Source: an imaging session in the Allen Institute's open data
# What VIP dendrites hear: sharply tuned inputs, and a few that fill the gaps when the mouse runs

VIP interneurons in visual cortex have odd habits. They are active when a mouse runs, strong full-screen patterns often silence them, and their activity can climb through the grey pause between images. These habits are known from the cells' output, which leaves open whether a VIP cell builds them itself or receives them ready-made.

This session looked at the input side, measuring glutamate as it arrived at 52 small sites on VIP dendrites. Most sites carried ordinary visual signals, and half reliably favoured particular gratings. Three stood out. During running they were active in the pauses and fell quiet during the pictures, and during rest this pattern all but vanished. Something much like the VIP cell's signature was therefore already present in a small minority of its excitatory inputs. Surprising pictures, in contrast, added little to the total input.

## The circuit and the experiment

VIP cells are inhibitory neurons named for vasoactive intestinal peptide. They mainly inhibit somatostatin interneurons, which in turn inhibit pyramidal cells, so exciting a VIP cell can release a brake on the surrounding cortex. Somatostatin cells inhibit VIP cells in return, and the outcome depends on both locomotion and the stimulus (Dipoppa et al., 2018, Neuron). The glutamate that drives VIP cells comes from local pyramidal cells, other cortical areas and the thalamus.

The mouse was a ten-week-old female whose VIP cells made the fast glutamate sensor iGluSnFR4f. The injection coordinates point to left primary visual cortex. A two-photon microscope sampled twelve active stretches of dendrite in two fields about 130 times a second for 66 minutes. The depth and the number of parent cells are unknown. Each site is a putative synapse, although it may catch glutamate from more than one axon. Signal sizes are given in points, one point being a fluorescence change of 1% of the site's baseline (1% ΔF/F).

The mouse watched passively, running during 44% of presentations and sitting still during 47%. A full-screen drifting grating appeared for 367 ms every 700 ms. Three random blocks mixed 15 directions with blanks. Between them came two repetitive blocks of 18 minutes, in which one direction filled 94% of the slots, first 0° and later 90°. The remaining slots held rare directions or nothing at all. Small patches then mapped receptive fields.

Imaging and stimulus clocks agreed, and responses kept their timing through the hour. The screen's own delay was not measured, so all latencies include it.

## Inputs that fill the gaps

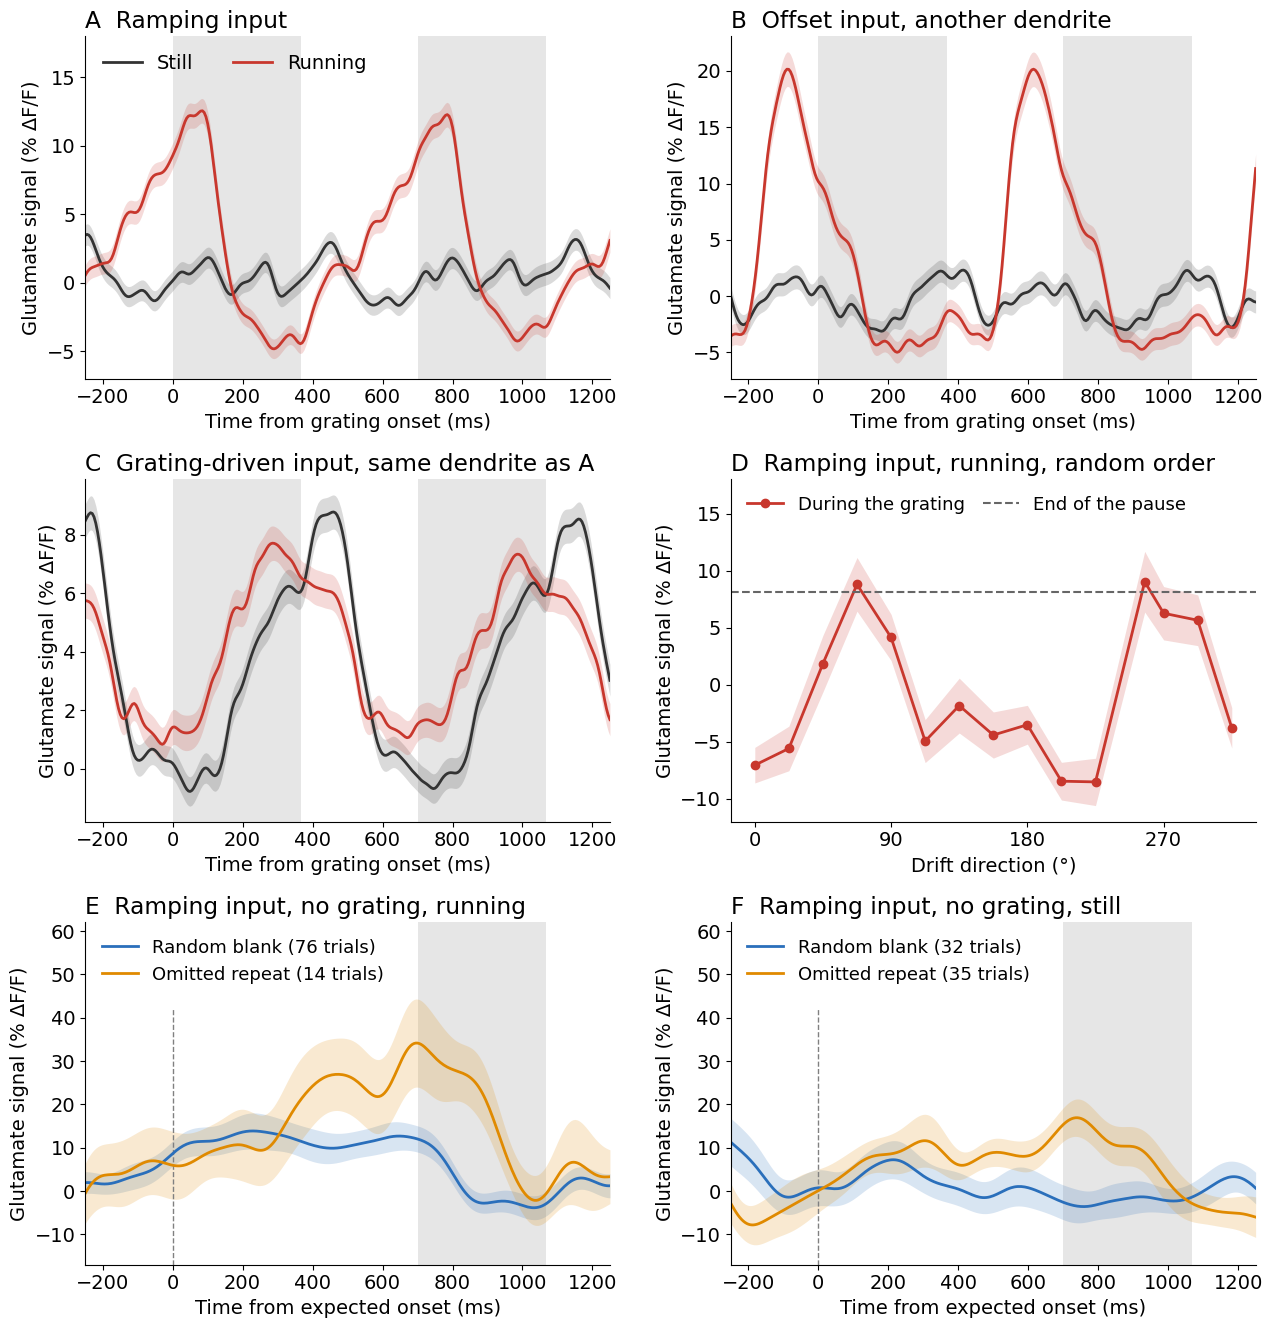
*Grey bars mark gratings, and zero here is each site's level at the end of the pause during rest. Bands in all figures show standard errors.*

**1. Three inputs clearly prefer the grey screen, chiefly when the mouse runs.** One of them ramped upward through each pause and collapsed between 110 and 170 ms after the next grating began. During running its signal was 12 points higher at the end of the pause than during the grating (95% interval 10 to 14). During rest the difference was −0.7 points, indistinguishable from zero. A second site on the same dendrite showed a weaker version, 5.6 points during running, and reversed to a small grating response at rest.

The third input, on another stretch of dendrite, gave a burst about 250 ms after the grating ended. Its preference for the pause was 15 points during running and −0.4 at rest. This burst depended on what had just disappeared, reaching about 50 points after the best direction and about 3 after the worst. Three further sites preferred the pause by only 3 to 4 points during running, so the clear cases are probably the strong end of a range.

The clear cases were picked out after inspection, but all three showed the running pattern in each of the five blocks. Tissue movement is a poor explanation. The signals were locked to the gratings, while running speed varied by only 2% over the stimulus cycle. Another site on the ramping input's own dendrite rose with each grating, by 5 points during running and 6 at rest. Pupil size was not available, so running here also stands for the arousal that accompanies it.

Not every grating silenced the ramping input. In random order, nine directions lowered it by 10 to 17 points, while five near 90° and 270° lowered it by 4 or less, although 90° did suppress it when repeated. Small patches in the region of space that drove the other inputs also suppressed it, by about 6 points relative to distant patches. The simplest account is a presynaptic neuron that running excites and most patterns inhibit, and that recovers over several hundred milliseconds.

When no grating came, the ramp's course depended on context. During blanks in the random blocks it levelled off, about 3 points above its usual level at the end of a pause. When a repeated grating was omitted it kept climbing, to 11 points above that level (p = 0.02 for the difference). This happened in both repetitive blocks, and even at rest. The extra climb could reflect expectation or a stronger rebound after long repetition.

Other work shows that high-contrast gratings suppress VIP cells (Millman et al., 2020, eLife) and that VIP activity ramps when familiar images are omitted (Garrett et al., 2020, eLife). A study of higher visual and parietal cortex in passively viewing mice attributed such ramps to relaxation after the last stimulus (Huang et al., 2026, Science Advances). This session adds that a ramp can arrive through an excitatory input. My guess is that it comes from contrast-suppressed cells in cortex or thalamus. Whether so few sites can steer a VIP cell's firing is unknown.

## A mixed supply of visual signals

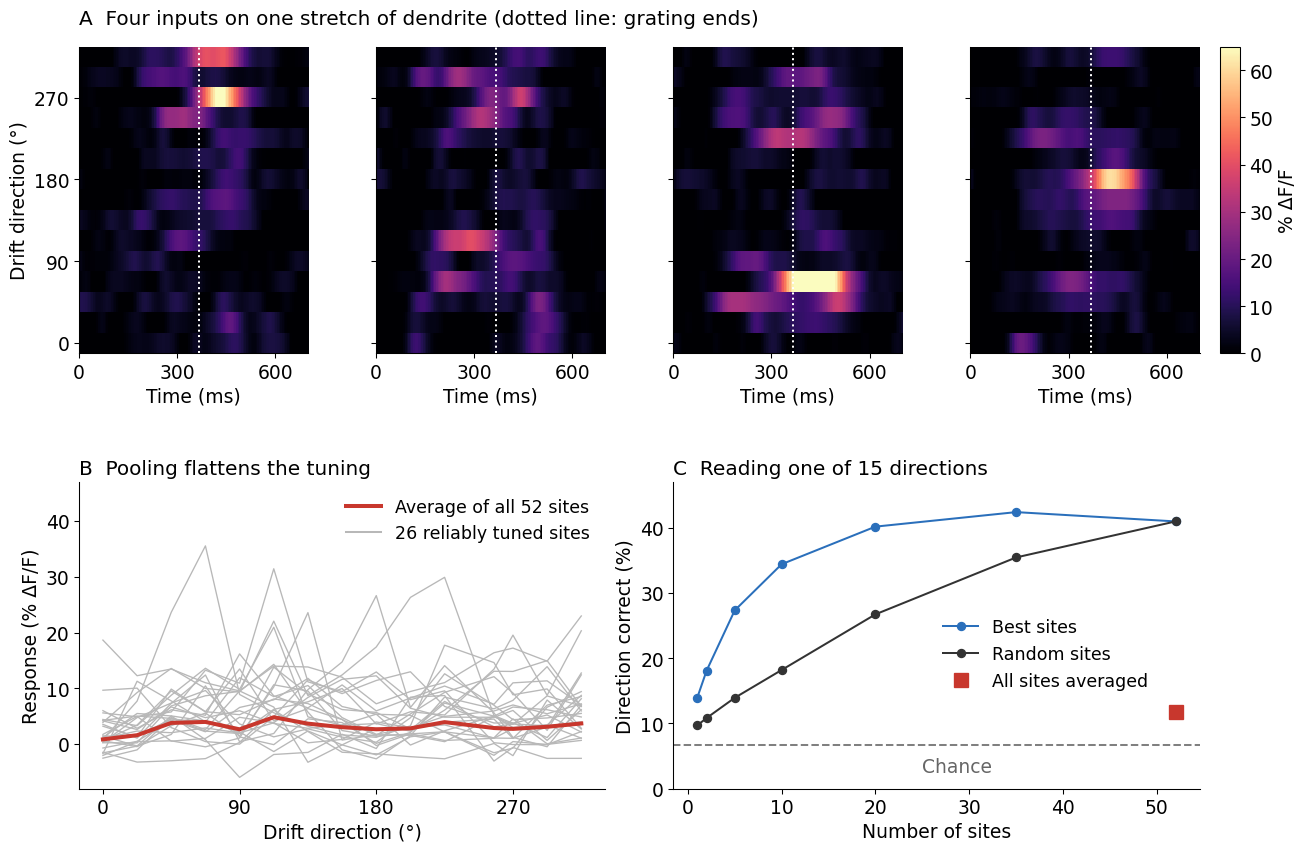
**2. Single inputs are selective, and their average is broad.** Direction affected 43 of the 52 sites beyond what shuffled trials allow. Averaged over all directions, 28 sites rose above their level during blanks, and only the ramping input fell below it.

Half of the sites, 26, had tuning that was both sizeable and repeatable. On trials not used to choose the preference, their median best response was 12 points. It fell to 49% of that size at the neighbouring directions, about 22° away, and to 24% at right angles. The opposite direction gave 53%. Tuning persisted from the first random block to the last, some 50 minutes later, with a median correlation of 0.66.

The dendrites did little to sort these inputs. One stretch carried seven reliably tuned sites with seven different best directions. Tuning curves correlated at 0.12 between sites on the same stretch and 0.03 between stretches, against 0.68 for a site compared with itself. The small local excess was statistically real, but it was largest among close neighbours, where shared light or glutamate could produce it.

Pooling erased most of the selectivity. Thirteen of the 15 directions raised the average of all sites by between 2.6 and 4.8 points, with 0° and its neighbour weaker. From one presentation, the size and timing of the 52 separate responses identified the direction on 41% of held-out trials, and size alone on 30%, where chance is 6.7%. The average of the sites managed 12%. Five random sites gave 14% and twenty gave 27%, whereas the best five gave 27% and the best twenty 40%. Single inputs were noisy, with direction explaining a median of only 4% of a tuned site's trial-to-trial variance.

VIP cells are known to be broadly tuned (Mesik et al., 2015, Frontiers in Neural Circuits). These data favour broad tuning by convergence, in which a cell collects selective partners with little regard to their preferences. The inputs did share a place in the visual field. Of 14 sites sensitive to patch position, 12 responded best along the same edge of the mapped area, so their fields probably extended beyond it.

**3. The inputs take turns, and the total builds slowly.** The earliest tuned inputs reached half their peak at about 120 ms. Peaks for the preferred direction were spread from 180 to 505 ms, with a median near 390 ms. The average input consequently climbed from about 150 ms to a maximum at 450 ms, which, allowing for the response delay, corresponds to the grating's last moments. Direction was best read at 400 to 450 ms, when a 50 ms glimpse gave 27% correct, against 14% at 150 to 200 ms.

The order was not a fixed property of the synapses. One input peaked at 155 ms for one direction and at 425 ms for the opposite one. Among 21 sites that answered both repeated gratings, peak times typically repeated within 20 to 25 ms for the same grating but differed by 45 to 70 ms between gratings.

The likely cause is that many presynaptic cells fire when a bar of the right brightness crosses their receptive field. Each grating drifted through only about three quarters of a cycle, presumably from the same starting position, so some inputs would have had to wait for their bar. Part of their apparent direction preference may therefore be a preference for bar position.

**4. No site was wholly indifferent to the screen.** Five sites, about one in ten, failed the basic tests for a grating response, direction tuning, an offset response and a receptive field. Yet over more than a thousand repeats of one grating, all five showed a stimulus-locked ripple of a few points. Every one of the 52 sites followed at least one of the two repeated gratings. Weak ripples could reflect spillover from nearby synapses or background fluorescence. Sites were also detected by their activity, so truly silent synapses would have been missed.

## Running changes the mix

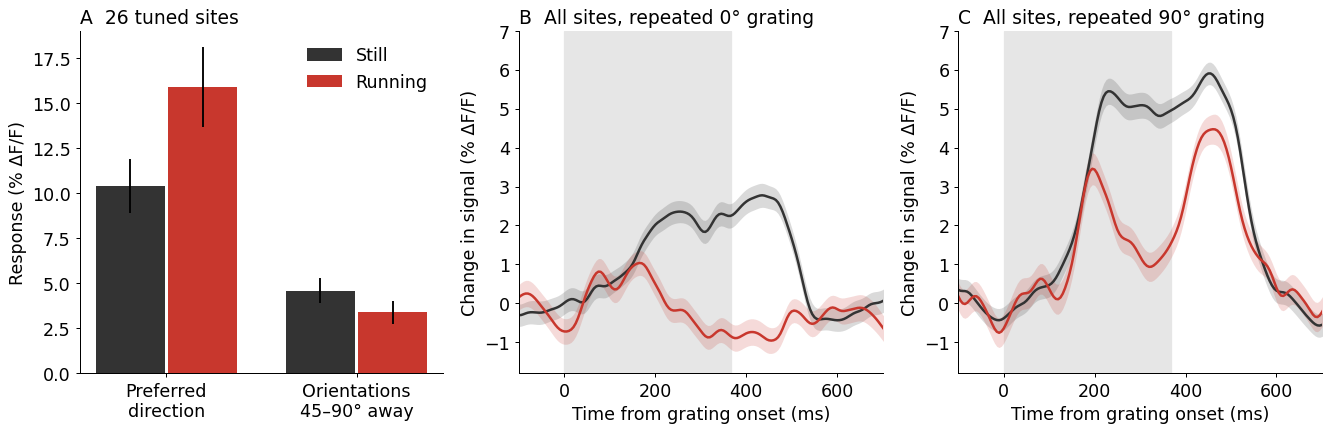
**5. Running strengthens preferred responses without enlarging the total response.** At the 26 reliably tuned sites, the response to the preferred direction grew from 10.4 points at rest to 15.9 during running, and 20 of the 26 increased. Preferences for this comparison came from a separate block. Responses to orientations 45° or more away did not grow, measuring 4.6 points at rest and 3.4 during running.

The inputs thus became more informative. Direction was read correctly on 48% of running trials and 28% of still ones. The advantage held within the first block (53% against 30%) and within the last (41% against 22%), so slow drift does not explain it. The inputs were only a modest guide to running itself. Their signals on one trial ranked a running trial above a still one 71% of the time, where chance is 50%.

The average response of all sites shrank. For random gratings it was 3.5 points during rest and 2.9 during running, and the drop widened to 1.7 points between trials from the same two minutes. The repeated 0° response fell from 2.1 points to about zero. The repeated 90° response began at the same time in both states but was cut short by a trough near 300 ms during running. It fell from 4.6 to 2.4 points, although all the running in that block came in its first seven minutes. Most of each drop for the repeated gratings remained when the three gap-filling inputs were excluded.

A plausible mechanism is that running raises both gain and inhibition in the presynaptic network. Well-matched cells would then fire more, while poorly matched cells would be cut short. Shifts of the eyes, which were not tracked, could also reshape the responses. These measurements compare each grating with the pause before it, so a smaller response can also mean a busier pause. They cannot exclude a steady rise in glutamate during running, and the sensor does not see acetylcholine, another known route by which running excites VIP cells.

## Repetition and surprise

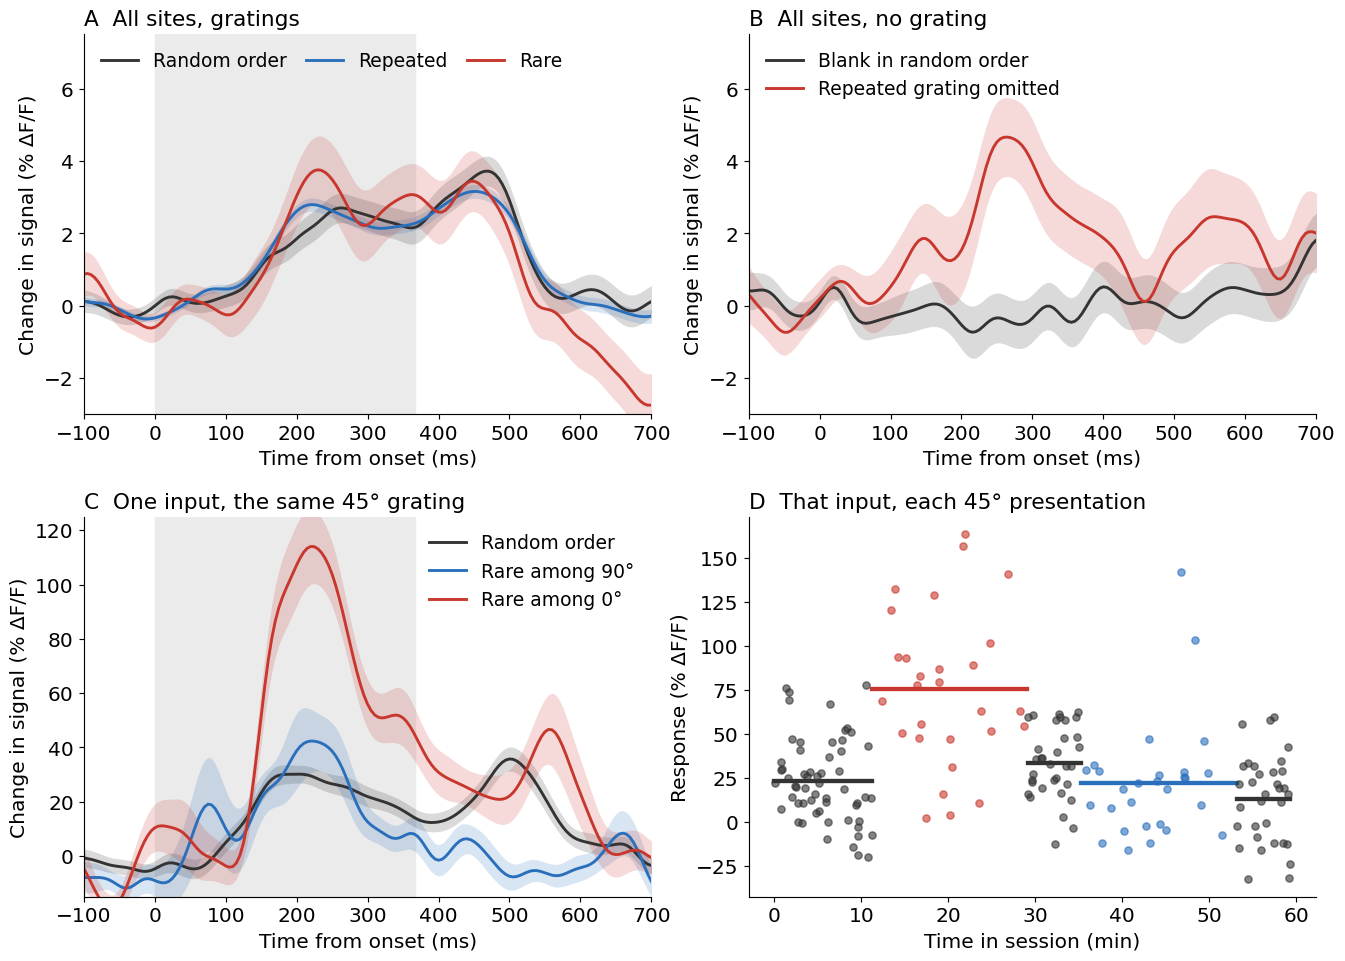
**6. Total input barely distinguishes a rare grating from a common one.** Averaged over all sites, the response was 2.6 points for rare gratings, 2.4 for repeated ones and 2.4 for the same directions in random order. With direction, running and time in the session accounted for, rarity added 0.3 points (95% interval −1.1 to 1.7). A doubling of the response is unlikely, but a moderate boost remains possible.

Measured without subtracting the preceding pause, rare gratings did stand 1.4 to 2.4 points above the random-order level, depending on the baseline used. Much of that excess was present before the grating could have reached the cortex, so it cannot all be a reaction to surprise.

The steady average concealed some adaptation. The ten inputs best driven by 90° gave 10.5 points in random order and 7.4 when that grating was repeated, a loss of about 30%. Choosing the ten from the repeated trials instead gave a loss of about 16%. The weak responses to 0° did not adapt measurably. Fatigue confined to the most strongly driven cells or synapses would explain this, and would be diluted in a dendrite that pools many others.

**7. One input tripled its response to a rare grating, in one context only.** Between 150 and 400 ms, this input gave 23 points to a 45° grating in random order. When 45° appeared rarely among 0° gratings, it gave 75 points. The increase appeared during both running and rest, and in this time window, chosen after inspection, it survived the search across all sites and rare stimuli. The random blocks before and after gave 23 and 34 points, which argues against steady drift.

When the same grating was equally rare among 90° gratings, the input gave only 22 points, and rare 90° gratings in the 0° block got no boost. Rarity alone therefore did not drive it. Nor did the immediately preceding picture, since the response stayed at about 24 points after a single grating at or near 0° in the random blocks. The input was also about 9 points more active on ordinary and empty trials of the 0° block, which accounts for a small part of the boost.

This input preferred 67.5°. My guess is that minutes of 0° gratings left its parent cell rested while tiring the cells that suppress it, whereas 90° gratings lay close enough to its preference to adapt it. Such a cell would look like a surprise detector in one block without making any prediction. It is one site, and each context was tested once.

**8. A missing grating may evoke a brief pulse of input.** When the repeated grating failed to appear, the average signal rose to a peak about 270 ms after the expected onset. Between 200 and 330 ms it stood 3.7 points above the preceding pause in one block and 3.6 in the other. Blanks in the random blocks gave no such peak on average, and the difference beat shuffled trials even allowing for the search over time (p = 0.001). The pattern across sites did not resemble the response to the missing grating.

The evidence weakens under closer control. There were only 56 usable omissions, and most fell during rest, whereas most random blanks fell during running. The 13 omissions during running gave just 0.9 points. Among still trials alone, omissions gave 4.2 points and blanks 2.0, a difference compatible with chance (p = 0.24). Over the full response period the adjusted excess was 2.0 points (p = 0.04), and without the offset input it was 1.5 (p = 0.10). The pulse could be a timed signal from another area, or a rebound in circuits driven rhythmically for many minutes. This session cannot separate either from an effect of behavioural state.

## What this suggests about VIP cells

In this one mouse, VIP dendrites received a mixture of selective visual inputs whose average mostly reported that a pattern was present. That average rose during the kind of strong grating that suppresses VIP cells in other studies. If these cells were suppressed too, which was not measured, inhibition is a more likely cause than a general loss of excitation.

Running changed which inputs were active and when. Tuned inputs became more selective, gratings on average added less glutamate to the level in the pause, and a few inputs began to fill the pauses. My working guess is that this shift, together with inhibition during the gratings, helps move VIP activity toward moments of weak visual drive. Recording a VIP cell's firing alongside its gap-filling inputs would test that idea.

